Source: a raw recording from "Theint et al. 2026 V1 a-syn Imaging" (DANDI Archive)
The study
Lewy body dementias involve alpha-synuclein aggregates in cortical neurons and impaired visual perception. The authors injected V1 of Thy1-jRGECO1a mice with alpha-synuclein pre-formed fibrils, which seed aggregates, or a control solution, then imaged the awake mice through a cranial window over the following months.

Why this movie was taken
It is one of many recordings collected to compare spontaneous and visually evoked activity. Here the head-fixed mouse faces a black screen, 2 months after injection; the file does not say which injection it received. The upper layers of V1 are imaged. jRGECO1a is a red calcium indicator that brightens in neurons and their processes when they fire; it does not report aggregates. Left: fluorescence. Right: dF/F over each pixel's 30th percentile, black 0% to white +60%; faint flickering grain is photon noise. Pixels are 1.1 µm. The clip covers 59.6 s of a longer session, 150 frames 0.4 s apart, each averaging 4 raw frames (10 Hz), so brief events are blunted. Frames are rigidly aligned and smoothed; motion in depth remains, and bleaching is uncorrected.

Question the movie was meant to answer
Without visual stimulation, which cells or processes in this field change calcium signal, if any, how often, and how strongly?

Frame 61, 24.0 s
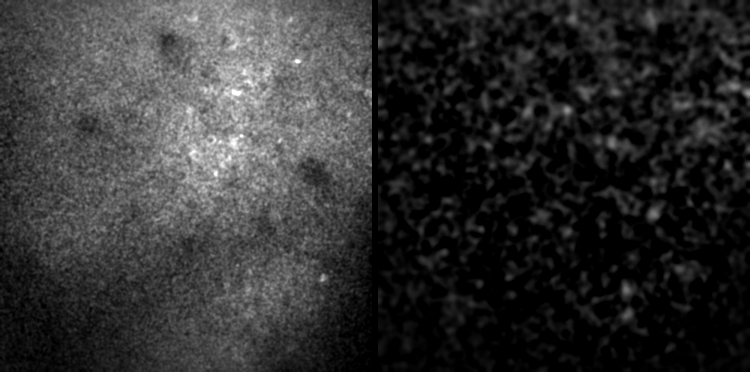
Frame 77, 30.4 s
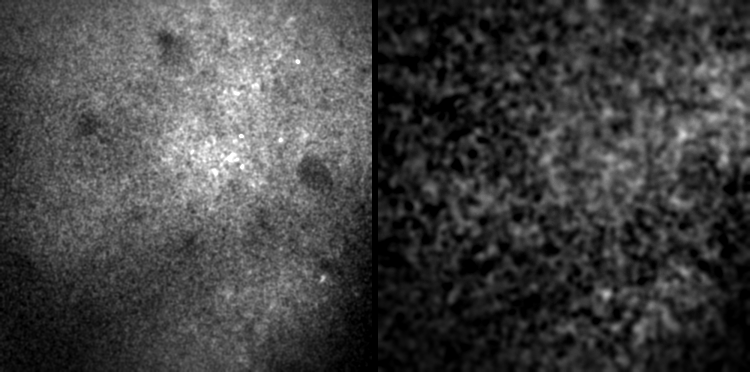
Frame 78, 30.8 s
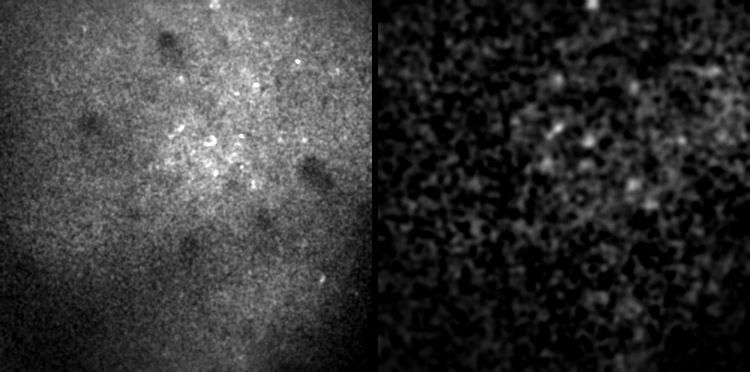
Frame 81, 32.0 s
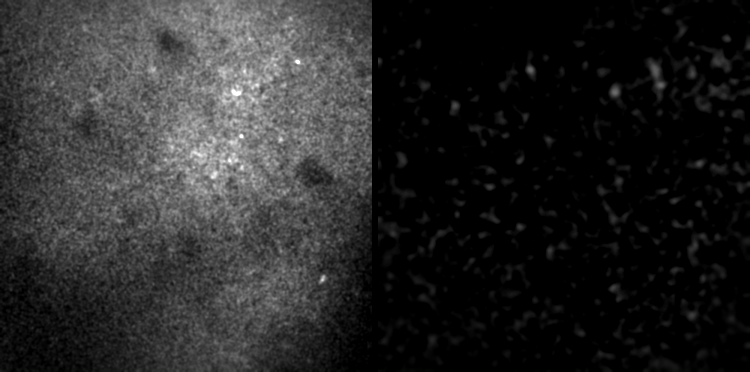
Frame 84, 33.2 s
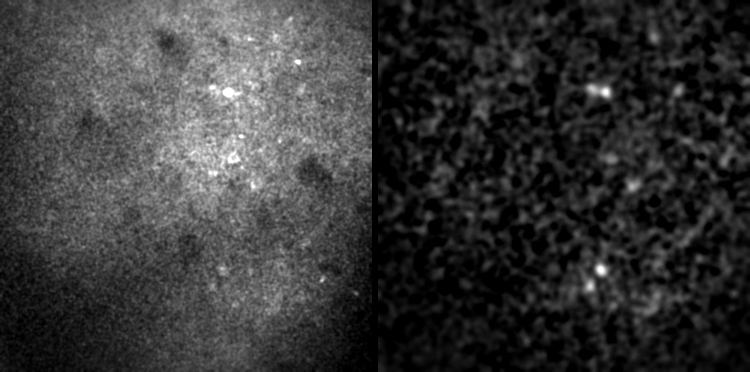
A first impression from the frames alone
One candidate hub neuron fires in many bouts, including the longest one in the clip, and mostly near shared neuropil rises. The frames show a compact signal at what looks like the same place at 16.8, 30.8, 36.4, 45.6, 47.6, 52.4-52.8 and weakly 53.6 s. The notes add 28.4 and 31.2 s and a sustained 45.6-48.4 s bout. The notes link only some of these, and the strict count in the summary gives no site more than three events, so this cell's participation may be underestimated. Most bouts fall on, just before or just after a haze rise (16.4-16.8, 30.4, 36.4, 43.6-44.8, 52.8 s). The 45.6-48.4 s bout outlasts the haze by seconds. Because jRGECO1a in Thy1 mice clears in a few hundred milliseconds, that bout implies repeated spiking. Inference: a strongly population-coupled, unusually persistent neuron that may take part in most local bouts. Hyperexcitability is possible but cannot be tied to synuclein, because the injection is unknown.

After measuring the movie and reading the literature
Busiest neuron in view, but not a hub
In one minute of spontaneous activity in mouse visual cortex, one nerve cell lit up about nine times, the most of 69 active sites, but it did not fire together with the other cells more than chance, and each of the five other movies also has a busiest site.

The test the hub claim most needed came out against it: other active sites are no more active during this cell's bouts than by chance (2.14 against 2.24, p 0.66). A simulated cell with half its active frames in the field's busiest frames would have been caught 98% of the time, a quarter-locked one only 41%. Strong coupling is therefore unlikely; weak coupling is not excluded. The full session and deconvolution were unavailable.

What is seen is a single neuron, about 12 µm across, with a ring and brighter cap, that lights up in nine bouts in one minute (22 of 150 frames above z=4). All the reader's times are confirmed. Two hundred cell-free spots average 0.27 such frames. Stable centroids, one dominant spatial component and correlated rims argue for one cell. Residual shift is at most 0.3 px, and static spots do not follow it.

It ranks first of 69 active sites in active frames (22; next 17) and in longest uninterrupted run, 2.4 s. With one-frame gaps bridged its longest bout is third, and 22 sites have four or more bouts. Being repetitive and persistent is thus a matter of degree. The published half-decay of 110-180 ms, from anaesthetised mice, suggests continued spiking in the long bout; that is inferred.

The evidence for coupling is a weak correlation with the surrounding neuropil glow, r 0.17-0.24, uncorrected p 0.02-0.035. Against each site's own haze it ranks 10-18 of 69, and second to fifth among the ten most active. It falls to 0.11 without one event, is 0.02 in the first half and 0.32 in the second, and cell-free sites reach 0.19 at their 95th percentile. Five of ten haze peaks coincide with a bout, three being expected (p 0.11).

A busiest site appears in five of five other movies (14-38 active frames). The cell could not be re-found in two later recordings of this mouse. Cause and mechanism are untested: injection, aggregates and behaviour are not in the file, so nothing can be said of synuclein.

Processing did not make the bouts, but averaging blurs their length and a 60 s excerpt may not represent the session. The source paper could not be opened; the record does not mention the cell. The nearest opened paper shows a distribution of population coupling across mouse visual cortex (PMC7224697), leaving only this cell's numbers as new. I judge it an ordinary very active neuron, about 87% likely; a strong hub, about 4%.

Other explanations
1. Strongly population-coupled hub (~4%). Needs co-activity with other cells: tested and came out against (p 0.66, with power 98% for a half-locked cell). For: weak haze correlation, carried by the second half and largely by one event.

2. Weakly to moderately coupled neuron (not excluded; overlaps with the best explanation). Power is only 41% for a quarter-locked cell.

3. Two overlapping cells or a cell plus a process (~5%). For: the cap is brighter in most events. Against: one dominant component, rims correlated at 0.70-0.74, stable centroids.

4. Hyperexcitability from pathology. Cannot be tested: injection and aggregates are unknown. Against its being needed: 5 of 5 other movies have a comparable busiest site.

5. Motion, focus or noise (<3%). Against: static spots and residual shift do not follow it; random sites rarely cross threshold. Movement in depth was not measured directly.

6. A remote partner at (335,252), r 0.40: 0.21 without frames 111-125, p 0.056 after maximum over sites. Not established.

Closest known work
Nearest opened: PMC7224697 (passages read). Two-photon imaging of 15,281 mouse visual cortex neurons with a distribution of population coupling; it cites Okun et al. 2015 for diverse coupling. Same: coupling of single neurons to the population from calcium traces. Differs: stimuli, many mice, no focus on the busiest cell. Left as new here: only this one cell's numbers.

PMC6181368 (passages read). Thy1-jRGECO1a in V1, half-decay 110-180 ms. Same indicator; anaesthetised and visually driven.

PMC8643497 (passages read). Fibril-seeded mice, somatosensory cortex at nine months: raised spontaneous activity, pairwise correlation unchanged at rest and raised during whisking. Same: awake imaging after fibrils. Differs: area, route, age, group statistics.

PMC8376248 (passages read). Spontaneous and evoked ensembles in visual cortex layer 2/3. Differs: ensembles, not a single busy cell.

PMC11291145 (not opened; seen only in search). Motor cortex hyperexcitability with synuclein aggregation.

Okun 2015 (PMC4449271) and PMC3139709 (recalled as work on highly active neocortical neurons) were not available: leads only. No opened passage documents skewed activity in V1 at rest; that part is general knowledge.

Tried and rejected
Two cells, by components and sub-region traces: rejected. Residual motion, with static spots as controls: rejected. Hub by coupling to sites, co-activity, haze-peak hits, and bout-triggered neuropil (p 0.056-0.15), then with power, own-haze and split-half tests: not supported. Remote partner: p 0.056, not established. Re-identifying the cell in later sessions: failed. Uneven activity, 6 active frames in the first half and 16 in the second: not explained. The mean-of-sites test is insensitive to haze: a synthetic haze-locked cell gave only 0.24 there, though 0.57 with the haze itself.

Processing: could not create the bouts, because neighbouring spots and random sites processed alike stay quiet. It does matter elsewhere: averaging four frames (2.5 Hz) merges spikes and blunts short events, so bout length and number are approximate; the 60 s excerpt (600 of 3000 raw frames) may catch an unusually busy minute; 8-bit clipping touches 109 pixel-frames in the cell's box, making peaks lower bounds; one optical plane misses cells above and below. Sites were chosen by having at least one strong event, so silent cells are absent and '69' is active sites, not all neurons; not all are verified somata. Full-session 10 Hz deconvolution could not be run.

